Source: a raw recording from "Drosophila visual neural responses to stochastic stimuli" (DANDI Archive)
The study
The authors manipulate ion channel expression in single neuron types of the fly's motion-detection circuit and image neurons in the optic lobe of living flies viewing visual stimuli, to ask how the timing of excitatory and inhibitory inputs relates to the speed tuning of motion detection.

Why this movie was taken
It belongs to a set imaging Tm3 axons in control flies and in flies with RNAi in Tm3 against either the potassium channel slowpoke or the calcium channel cacophony. Tm3 is an excitatory medulla input to the direction-selective T4 cells. This female Drosophila melanogaster has slowpoke RNAi. Two-photon imaging (930 nm); one grey panel shows GCaMP6f fluorescence in Tm3 axons, brighter as calcium rises. The clip covers 0 to 59.69 s in 195 frames, about 0.31 s apart, each averaging 4 raw frames (stated rate 13 Hz; the series header says 3 Hz, taken to be an error), so faster changes are blurred. It is an excerpt from a longer session; what was shown during it is not stored. Stored frames appear motion-corrected, which can leave black margins and jumps. 1 px smoothing, fixed contrast, gamma 0.9, enlarged 2x; bleaching not corrected. Horizontal stripes or uniform flicker are probably stray stimulus light. No scale; orientation may be rotated or mirrored.

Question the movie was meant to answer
How does calcium in Tm3 axons vary over time and between places during a visual-stimulus session in a fly with slowpoke RNAi in Tm3?

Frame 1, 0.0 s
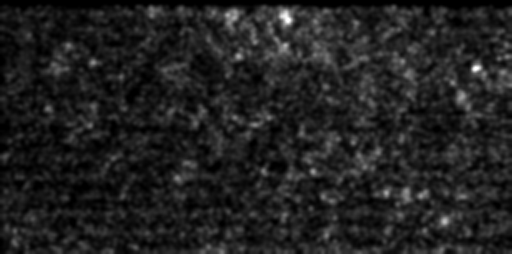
Tm3 neurons carry brightness-increase (ON) signals through the fly's medulla. From other work, they collect input in the outer medulla, largely from the lamina cell L1, whose glutamate signal is inverted there. Their axons release acetylcholine in layers M9-M10, where T4 dendrites compare it with differently timed excitation and inhibition to compute motion direction, and they continue to the lobula. Depolarization opens voltage-gated calcium channels such as cacophony, driving release and brightening GCaMP6f. Slowpoke, a calcium-activated potassium channel, normally helps end that depolarization, so knocking it down might prolong or reshape the axonal response. That is the prediction being probed, and one fly without a control cannot settle it.

At this moment the axons look mostly quiet: GCaMP6f signal is dim and patchy, barely above photon noise, with a few compact bright spots and short strands that are probably boutons or axon segments. No array of terminals is lit together, so nothing here indicates a shared ON response. A single frame cannot tell whether the bright spots hold more calcium, more indicator or simply more in-focus membrane; their change over time will. Because each frame averages about 0.3 s, a brief transient would be blunted.

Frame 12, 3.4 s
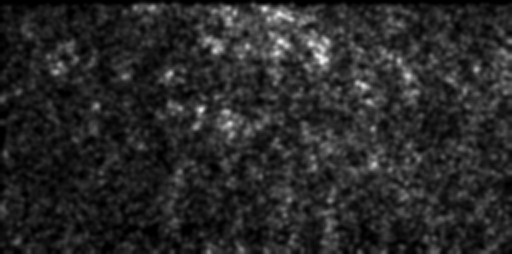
Several groups of Tm3 terminals now raise their calcium at nearly the same time, the first sign of shared activation. Until 2.8 s the axons stayed near baseline; by 3.4 s clusters across the central part of the array, and more weakly to one side, are brighter, while much of the remaining neuropil stays dim. That patchiness argues against stray light, which would lift the whole field. Some clusters brighten where faint signal was already present, which favours calcium entry into existing boutons over new tissue drifting into focus, though a small focal shift is not excluded.

The likely cause is a brightness increase reaching several neighbouring columns, depolarizing their Tm3 axons and opening calcium channels, but the stimulus is unknown. One bouton group at the array's edge was visible throughout, so it probably has high resting signal, whereas some isolated early spots faded. How quickly this rise decays will matter for slowpoke, but needs control flies.

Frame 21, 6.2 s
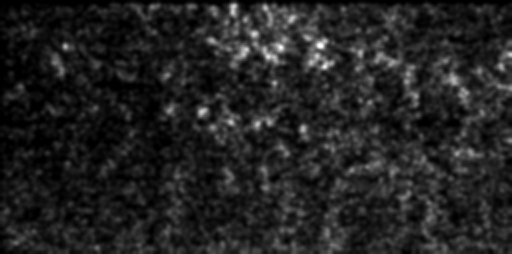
The same groups of Tm3 terminals stay active for about three seconds, in waves rather than one short pulse. The central clusters and a second, dimmer row of boutons deeper in the array dip at 3.7 s, reach about twice their resting signal at 4.3 s, stay high to 5.2 s, fall at 5.5 s and are back near twofold by 6.2 s. GCaMP6f usually decays within a fraction of a second, so a single brief calcium entry would probably have faded. Repeated or sustained depolarization is the likelier cause.

Stray light dims along with the terminals in some of these dips, but the dips and the elevation both remain once that background is subtracted. Boutons on one flank join at about one and a half times their resting level, while the opposite flank does not. A second slowpoke RNAi fly, at the same point of its session, shows the same rises and the same dip near 5.5 s, so the waves are most likely visual input common to both flies. Persistence of this kind therefore probably reports the stimulus, and cannot be credited to slowpoke loss without control flies.

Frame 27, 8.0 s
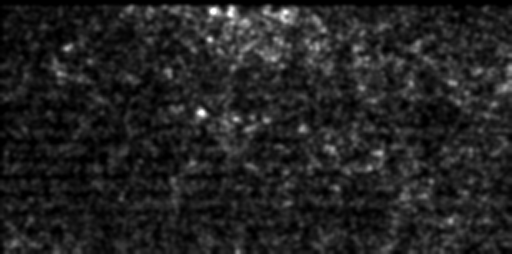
The Tm3 axons now produce a clear shared calcium transient, the largest so far. Between 6.2 and 6.5 s both bouton layers brighten together, along with thin axon-like strands running deeper, to at least four times their resting signal; the brightest boutons exceed the display range, so the true peak is higher. Calcium signal peaks around 6.5 to 6.8 s, has lost about half its rise by 7.4 s and is near the resting level by 8.0 s. Terminals on one side barely join in, and already visible boutons brighten most, so calcium entry explains this better than stray light or a focus shift.

Probably a strong brightness increase across many columns depolarized these Tm3 cells together, opening calcium channels along axon and boutons. Extrusion and buffering then cleared the calcium, with GCaMP6f unbinding adding some lag. One deep bouton clears more slowly, still near twice its resting signal at 8.0 s, perhaps because it took in more calcium.

The transient rides on the weaker activity of the preceding three seconds, which now falls away with it. Both parts of the bout, and their timing, recur in a second slowpoke RNAi fly. Whether slowpoke loss slowed this roughly one-second decay cannot be judged without controls.

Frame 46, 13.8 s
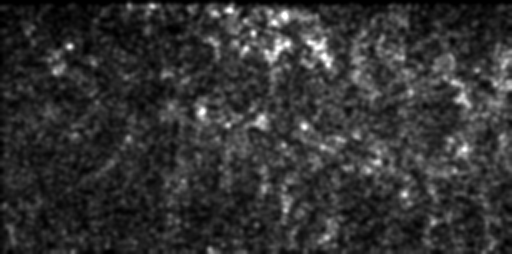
The Tm3 axons begin a second bout of shared calcium entry after about five quiet seconds. From 8.3 to 12.9 s both bouton layers stay near baseline, with only small fluctuations, and the slowly clearing deep bouton also reaches its resting level by about 9 s. Within the next 0.9 s, central terminals brighten sharply to about twice their resting signal and the deeper row lights up, along with short strands between and below the layers that are probably axon shafts. Boutons toward one flank join in, while the opposite flank again shows only a few brighter spots and a faint strand. This local sharpening of structures at known bouton sites favours calcium entry over stray light, although the background also rises.

A second brightness increase probably depolarized many columns together. The weaker flank may view a less stimulated part of visual space, or hold less indicator or in-focus axon. The quiet gap shows that the first bout did not leave lasting calcium elevation, but says little about slowpoke without controls. Activity first rose near 3.1 s and returns from about 13.5 s, an interval of roughly 10 s.

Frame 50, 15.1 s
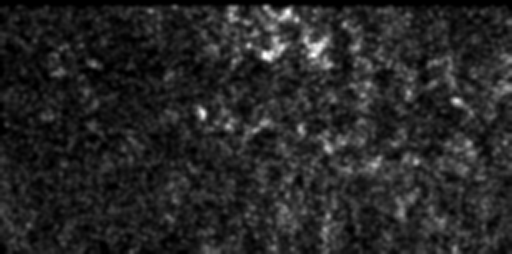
The Tm3 axons lose their second calcium rise almost completely within about 0.3 to 0.6 s, and both layers then rise again. At 14.2 s the central boutons of the upper layer are still bright, while much of the deeper row and the axon-like strands below it have already dimmed. By 14.5 s both layers are near baseline, where they stay at 14.8 s. At 15.1 s the same upper clusters return to nearly twice their resting signal, with the deeper row, the strands and the active flank. The opposite flank remains mostly dim.

The fall probably reflects channel closure, calcium buffering and extrusion, and the return a renewed depolarization. A second slowpoke RNAi fly shows the same dip and recovery at the same point of its session, so a gap in visual input explains the interruption better than a focus shift in this fly. The deeper structures' earlier fading may simply reflect their weaker starting signal. Clearance is quick here despite slowpoke RNAi, though only controls could show whether it is slowed.

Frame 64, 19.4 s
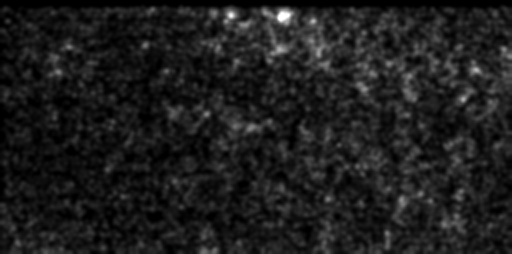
The Tm3 axons keep their calcium raised for almost three seconds, a plateau of repeated rises rather than a decline. From 15.1 to 17.8 s the upper clusters fluctuate between about 1.4 and 2 times their resting signal, with peaks near 15.1 to 15.4, 16.0 and 17.2 s. At 17.2 s the deeper row is nearly as bright as it was at 13.8 s, so this is another shared rise. Both layers then fall by 18.5 s.

Renewed depolarization probably kept calcium channels opening, since a single entry would have cleared, as the drop at 14.5 s showed. A second slowpoke RNAi fly holds a plateau over the same part of its session and also falls near 17.8 s, which points to visual drive rather than to slow clearance in this fly. With its start at 13.5 s, the bout has lasted a little over four seconds, much like the first.

At 19.4 s two upper boutons at the cropped edge are bright again while their neighbours remain dim. They may have local calcium entry or high resting signal, and any tissue shift is too small to explain them easily.

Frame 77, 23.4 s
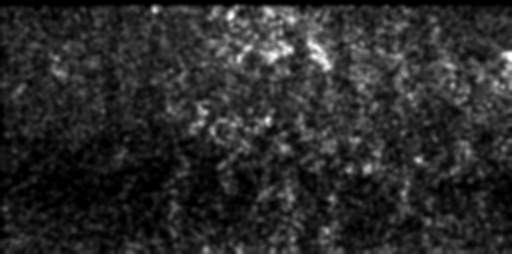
The Tm3 axons begin a third shared calcium rise after several quiet seconds. From 19.4 to 22.2 s both bouton layers stay near baseline, and the two bright upper boutons at the cropped edge gradually lose their prominence. At 22.8 s thin strands below the deeper row, probably axon shafts, show faintly and one deep bouton flashes, then dims again by 23.4 s. By then the central upper clusters, a short neighbouring strand and several deeper boutons are bright together, while the usually weak flank again contributes little.

A brightness increase probably depolarized many columns, opening calcium channels in terminals and shafts. The diffuse background also rises across the upper part of the field, even over the weak flank, so some of this gain is probably stray light; the sharper rise at known bouton sites still favours calcium entry. The lone bouton's earlier flash may be local activity or noise. The decay is not yet visible, so this rise says nothing about slowpoke.

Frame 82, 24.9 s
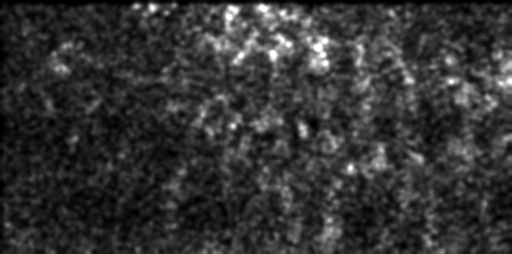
The Tm3 axons now produce a broader shared calcium rise, the second step of the third bout. The 23.4 s brightening is mostly gone by 23.7 s, and both bouton layers stay low through 24.6 s. Within the next 0.3 s the central upper boutons sharpen to about two and a half times their resting signal, the deeper row lights up in spots, and columnar strands on the active flank brighten between and below the layers, probably axon shafts. The weak flank keeps only its small, already visible bouton group. Some background rises too, but the strongest gain is at known bouton sites, favouring calcium entry.

A brightness increase probably depolarized many columns together, with calcium channels opening along shafts as well as terminals. The 23.4 s rise was brief, but it survives subtraction of the background, and a second slowpoke RNAi fly brightens at both moments of its session. Stray light therefore does not account for it; it was probably a weaker or shorter input. The third bout thus began near 23 s, again about 10 s after the one before. The decay of the new rise is not yet visible.

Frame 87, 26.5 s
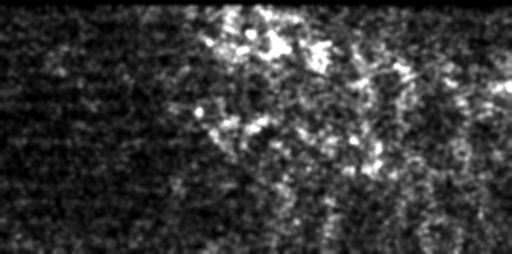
The Tm3 axons now produce their strongest shared calcium rise since 6.8 s, well above the second bout. Signal holds through 25.2 s, dips at 25.5 s without reaching baseline, and by 25.8 and 26.2 s is back at the 24.9 s level. By 26.5 s the upper clusters reach nearly four times their resting signal. The central upper boutons brighten until neighbours merge, the deeper row lights up along much of its length, and branching strands between the layers on the active flank stand out, probably axon shafts.

The weak flank stays dark, so neither stray light, despite faint stripes there, nor a uniform gain explains the rise. Brightness increases probably depolarized many columns and opened calcium channels along boutons and shafts, each input arriving before the calcium from the last had cleared. A second slowpoke RNAi fly climbs over the same part of its session to the same peak, which supports stimulus drive rather than a focus change.

The rises at 23.4, 24.9 and 26.5 s therefore belong to one bout with growing responses. Its decay is still unseen, so slowpoke's effect stays open.

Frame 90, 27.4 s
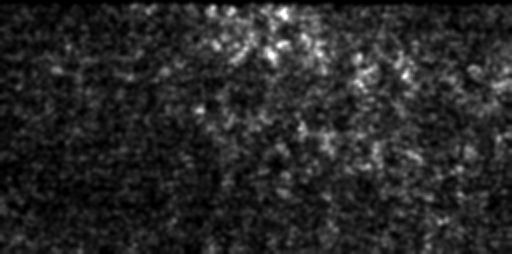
The Tm3 axons lose about two thirds of their largest rise of this bout within 0.9 s, a pace close to that of the first large transient. The central upper boutons stay bright but separate from one another at 26.8 s, weaken at 27.1 s and keep a modest remnant by 27.4 s. The deeper row breaks up into a few bright boutons, then nearly fades, and the strands below it dim too. This graded fall, strongest where signal had risen, fits calcium channels closing while buffering and extrusion remove calcium.

Single structures look less orderly. Thin strands between and below the layers, probably axon shafts, stand out at 26.8 s, just as one deep bouton dims, only to brighten at 27.1 s. One-frame swings of that size are close to the photon noise of a single bouton, so they need no separate calcium event; the averaged layers, which fall smoothly, are the safer guide.

The array recovers within about a second despite slowpoke RNAi, but control flies would be needed to tell whether that is slow.

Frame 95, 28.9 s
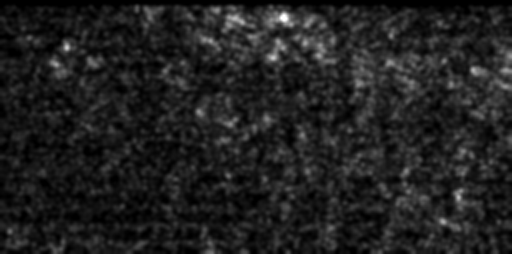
The Tm3 axons finish clearing the third bout and settle into a quiet state. The central upper boutons drop again by 27.7 s, as do the clusters on the active flank, and the deeper row loses most of its remaining spots by 28.0 s. After that, only single boutons fluctuate, such as one upper bouton that is bright at 28.0 and 28.9 s, with no array-wide rise. Calcium channels have probably closed, leaving extrusion to hold calcium low. This further fall stretches the decay from 26.5 s to roughly 1.2 s, still too coarsely sampled to reveal a slowpoke effect. From its first rise near 23 s the bout has lasted between four and five seconds, like the first two.

On the weak flank, the small bouton group is visible again from 27.7 s, just as its neighbours dim. Its frame-to-frame swings are only slightly larger than noise allows for boutons this faint, so they are no evidence of suppression by the surround. The flank as a whole neither rises nor falls with the array.

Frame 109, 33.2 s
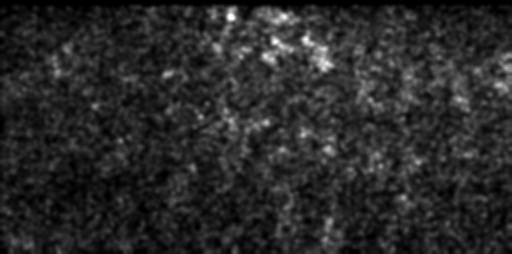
The Tm3 axons begin a fourth bout of shared calcium entry after more than four quiet seconds. From 28.9 to 32.6 s no array-wide response appears; one deep bouton looks brighter around 30.5 to 31.4 s, but by an amount that noise in a single bouton could produce. By 33.2 s the central upper boutons brighten sharply to nearly twice their resting signal, and the deeper row gains weaker spots. The background rises too, but the gain remains at known bouton sites once it is subtracted, as expected if depolarization opens calcium channels there.

The weak flank again shows no rise.

The four bouts began near 3.1, 13.5, 23 and 33 s. That is a regular spacing of about 10 s, with four to five active seconds followed by about five quiet ones, as if a stimulus epoch alternated with a rest. The individual peaks within bouts fall at different points and differ in size, which would fit stimuli that vary from one presentation to the next, though the stimulus itself is unknown. The decay is not yet visible, so slowpoke's effect stays open.

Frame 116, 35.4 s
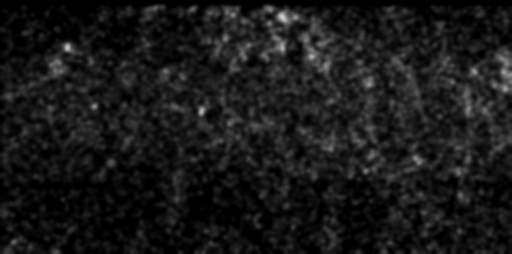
The Tm3 axons hold their fourth shared calcium rise for about 1.3 s, then drop back to near the resting level, mostly within a single 0.3 s step. The central upper boutons stay near one and a half to twice their resting signal through 34.5 s, drop by 34.8 s and are close to rest at 35.1 to 35.4 s. The deeper row stays only weakly raised over the same period, with separate boutons at 33.8 and 34.5 s and faint strands below, probably axon shafts, then fades. Its small dip at 33.5 s is no larger than the layer's usual fluctuation.

GCaMP6f lag alone probably cannot hold signal that long, so renewed or sustained depolarization likely kept calcium channels opening before extrusion prevailed. The response is clearly weaker than the peaks at 6.8 and 26.5 s. Since slowpoke RNAi is constant within a fly, the differing size and duration probably reflect differing visual input.

The weak flank's bouton group is clear at 34.5 s while the central array is still active, but its flicker is close to noise and marks neither activation nor suppression.

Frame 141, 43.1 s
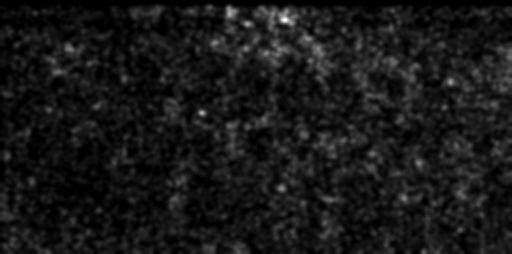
The Tm3 axons add a weak second phase to their fourth bout and then fall quiet for about five seconds. From 36.0 to 37.5 s the central upper boutons stay about 1.4 times above rest and the deeper row about 1.2 times, with no change on the weak flank. The background stays near its usual level, so faint stripes of stray light do not explain the gain. A weak visual drive probably kept some calcium channels opening until about 37.5 s, which makes this bout, from 33 s, a little over four seconds long like the others. From 39 to 43.1 s neither layer produces an array-wide rise, only small fluctuations.

Two upper bouton groups at the cropped edge remain prominent from about 37 s and fade slowly towards 42 s, while the deeper row is already quiet. Tissue shifts are too small to explain this easily. Slower calcium clearance or prolonged local entry in these boutons is possible, but their cropped position limits the reading.

The 10 s spacing of earlier bouts would place the next one near 43 s. The quiet interval says nothing about slowpoke, since visual input was probably absent or weak.

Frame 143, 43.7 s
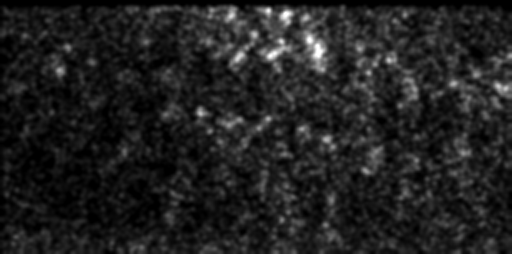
The Tm3 axons begin a fifth bout with a sharp shared calcium transient, rising within about 0.3 s from a dim array. At 43.4 s the central upper boutons brighten to nearly two and a half times their resting signal, together with the deeper row, columnar strands between the layers on the active flank and shaft-like strands below. The background rises too, even over the weak flank, but the gain at known bouton sites is there after it is subtracted. Depolarization across many columns has probably opened calcium channels along terminals and shafts.

By 43.7 s the strands and much of the deeper row have dimmed, while the central upper boutons stay bright. Thin shafts may clear calcium sooner, because their larger surface relative to volume speeds extrusion, or their weaker signal may simply sink into the noise earlier.

This bout starts about 10 s after the fourth, as the earlier ones did after their predecessors. That regularity strengthens the reading that alternating stimulus and rest periods pace the axons, while the differing peaks within bouts reflect what is shown. Slowpoke's effect on decay remains open.

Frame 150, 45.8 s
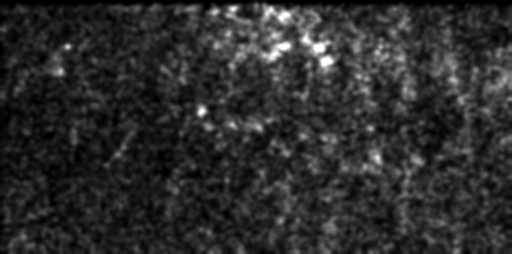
The Tm3 axons lose most of the first transient of this bout and then build their calcium up again over about a second. By 44.0 s most upper boutons and the deeper row have dimmed sharply even though the diffuse background rises, so lost stray light cannot explain the fall. The array stays about 1.4 times above rest at 44.3 s, with a few bright boutons. From 44.6 to 45.2 s the upper clusters already recover to between 1.7 and 2 times rest, and at 45.5 to 45.8 s they reach about 2.4 times while the background stays near its usual level, favouring renewed calcium entry. The deeper row rises with them and is still up at 45.8 s, most clearly at one end bouton.

Repeated or growing depolarization probably reopened calcium channels before the earlier calcium had fully cleared. Several rises within one bout also occurred between 13.8 and 17.2 s and between 23.4 and 26.5 s, so the input probably fluctuates throughout each active period.

The weak flank contributes only its usual boutons and a thin strand, probably an axon segment. The fall within about 0.6 s shows no obvious prolongation, but controls are needed to judge slowpoke's effect.

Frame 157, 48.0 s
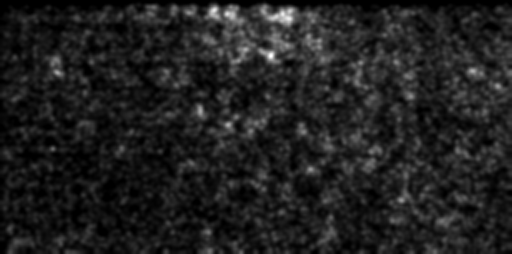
The Tm3 axons clear this rise mostly in a single 0.3 s step and then produce one more shared rise before the bout ends. The central upper clusters stay bright through 46.2 s, with some spread along the active flank, then shrink abruptly by 46.5 s. The deeper row drops in the same step, so both layers probably lost their drive together: calcium channels closed, and buffering and extrusion lowered the signal.

At 47.1 s both layers, the shaft-like strands below and the active flank brighten together again, to between one and a half and twice their resting signal, while the background and the weak flank stay unchanged. The rise is modest and spread over many boutons, but its shared timing favours renewed depolarization across columns. It fades through 47.4 and 47.7 s and is mostly gone at 48.0 s, while upper boutons at the cropped edge stay bright for longer.

From 43.4 s the bout has lasted four to five seconds. Its separate peaks rise and fall within about a second, so slowpoke RNAi does not hold these terminals active for long; subtler slowing would need controls.

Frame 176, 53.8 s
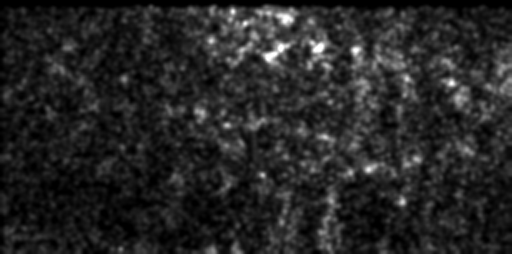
The Tm3 axons begin a sixth bout of shared calcium entry after about five quiet seconds. From 48.9 to 53.5 s both bouton layers stay near baseline. Only scattered boutons stand out, notably one deep bouton that is bright alone in a single frame at 51.1 s, hard to separate from noise, and a persistent one at the cropped edge. By 53.8 s the central upper boutons brighten to about twice their resting signal, several boutons of the deeper row light up toward the active flank, and shaft-like strands appear below. The weak flank stays dark with no background gain, so calcium entry after depolarization across many columns explains this better than stray light.

This bout starts just over 10 s after the fifth, so the alternation of four to five active seconds with about five quiet ones has now held for the whole recording. A rhythm that regular points to the stimulus schedule rather than to spontaneous activity of the axons, although the stimulus is not recorded here. The decay of this rise, and slowpoke's effect on it, remain unseen.

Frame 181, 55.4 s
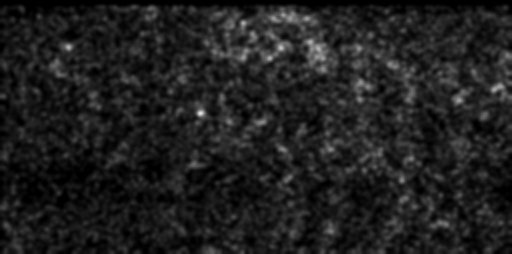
The Tm3 axons reach the peak of their sixth bout near 54.2 s and clear most of it over about 1.2 s. The central upper boutons brighten until neighbours merge, fall by about half their rise at 54.5 s, hold there through 54.8 s and leave a small remnant by 55.4 s. The deeper row holds through 54.2 s and then weakens, and the shaft-like strands below fade more gradually, nearly gone by 55.4 s. Calcium channels have probably closed in steps, with some renewed input around 54.8 s, leaving buffering and extrusion to lower calcium. The background rises at 54.8 s while the boutons are dimmer than at the peak, so loss of stray light does not explain the fall.

One deep bouton and one on the weak flank stand out at 54.2, 54.8 and 55.4 s but dim between. Swings of this size are near the noise of single boutons, while the averaged layers change in an orderly way, so they need not mean that focus moved.

The pace resembles the decay after 26.5 s, but whether slowpoke RNAi slows it needs controls.

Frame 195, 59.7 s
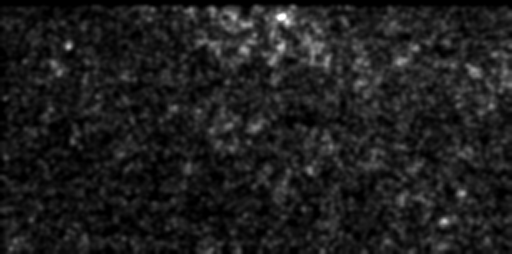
The Tm3 axons produce one more brief shared calcium rise, at 57.2 s, and then end the recording near baseline. In that frame the central upper boutons reach about twice their resting signal, and the deeper row, the strands below and the active flank rise by about half, while the background and the weak flank do not change. Most of it is gone by 57.5 s. A last short depolarization across many columns probably opened calcium channels; with it, the sixth bout has lasted about four seconds.

From 57.8 to 59.7 s the central upper boutons keep a small remnant of signal while the deeper row stays faint, so channels are probably mostly closed and extrusion is holding calcium low. Upper boutons at the cropped edge stay prominent to the end, as after earlier bouts, perhaps through slower clearance or prolonged local entry. The flicker of the deep and weak-flank boutons is close to noise.

Overall, the active array responds in bouts of four to five seconds about every 10 s, with individual peaks that mostly clear within about a second, while the weak flank does not join. Whether slowpoke RNAi shaped that decay needs more control flies and stimulus timing.

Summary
Tm3 neurons carry brightness-increase signals from the outer medulla to layers M9-M10, where they excite T4, and on to the lobula. Depolarization opens calcium channels such as cacophony in their axons. Buffering and extrusion then lower calcium, while slowpoke normally helps repolarize the membrane.

In this fly the axons alternated between active bouts of four to five seconds and about five quiet seconds (0.0 s is quiet). Six bouts began near 3.1, 13.5, 23, 33, 43.4 and 53.8 s, in two bouton layers and shaft-like strands together. Each held several rises: the largest peaked at 6.8 and 26.5 s, at about four times the resting signal, and others reached about 1.5 to 2.5 times (for example 4.3, 13.8, 17.2, 23.4, 24.9, 33.2, 43.4, 45.5, 47.1, 54.2 and 57.2 s). Single rises mostly cleared within about 0.3 to 1.2 s. The axons ended near baseline at 59.7 s.

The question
The movie answers much of it. Over time, Tm3 calcium rises in array-wide bouts about every 10 s, with a different pattern of peaks in each. The spacing suggests stimulus periods alternating with rest. A second slowpoke RNAi fly, matched by its position in the session, shows nearly the same time course over the 32 s both cover (correlation 0.94), including the 14.5 s dip and the brief 23.4 s rise. Visual input therefore very probably drove the bouts, although its content is unknown. Between places, central upper boutons change most in absolute signal, the deeper row and one flank follow in time, and the opposite flank shows no average response (15.1, 27.4 and 43.7 s). Single-boutons' flicker is close to noise. The movie cannot show what slowpoke RNAi changed. One control fly also gave shared bursts that lost half their rise in about half a second or more, so no difference is obvious, but brightness, depth and stimulus segment were not matched and sampling is slow.

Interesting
Two flies repeat the same sequence of rises and dips at the same session time. This suggests that the Tm3 population reports the stimulus reliably, down to changes of about 0.3 s. Confidence is high that the activity is shared between flies, lower on what feature drives it. The stored stimulus trace would allow a direct test, and control flies given the same sequence would show any effect of slowpoke.

One flank did not join the bouts. Its columns may view an unstimulated part of visual space, or hold less indicator or in-focus axon. The pattern is fairly certain, the cause is not. Mapping receptive fields alongside a calcium-independent red marker would separate these. Nothing here supports suppression by the surround.

Upper boutons at the cropped edge stayed above their earlier level for several seconds after each bout, when the deeper row was already quiet (19.4, 37.8 and 48.0 s). Slower clearance or prolonged local entry is possible. Confidence is low to moderate, because these boutons lie at the image border. Imaging with this layer centred, at full rate and beside controls, would test it.

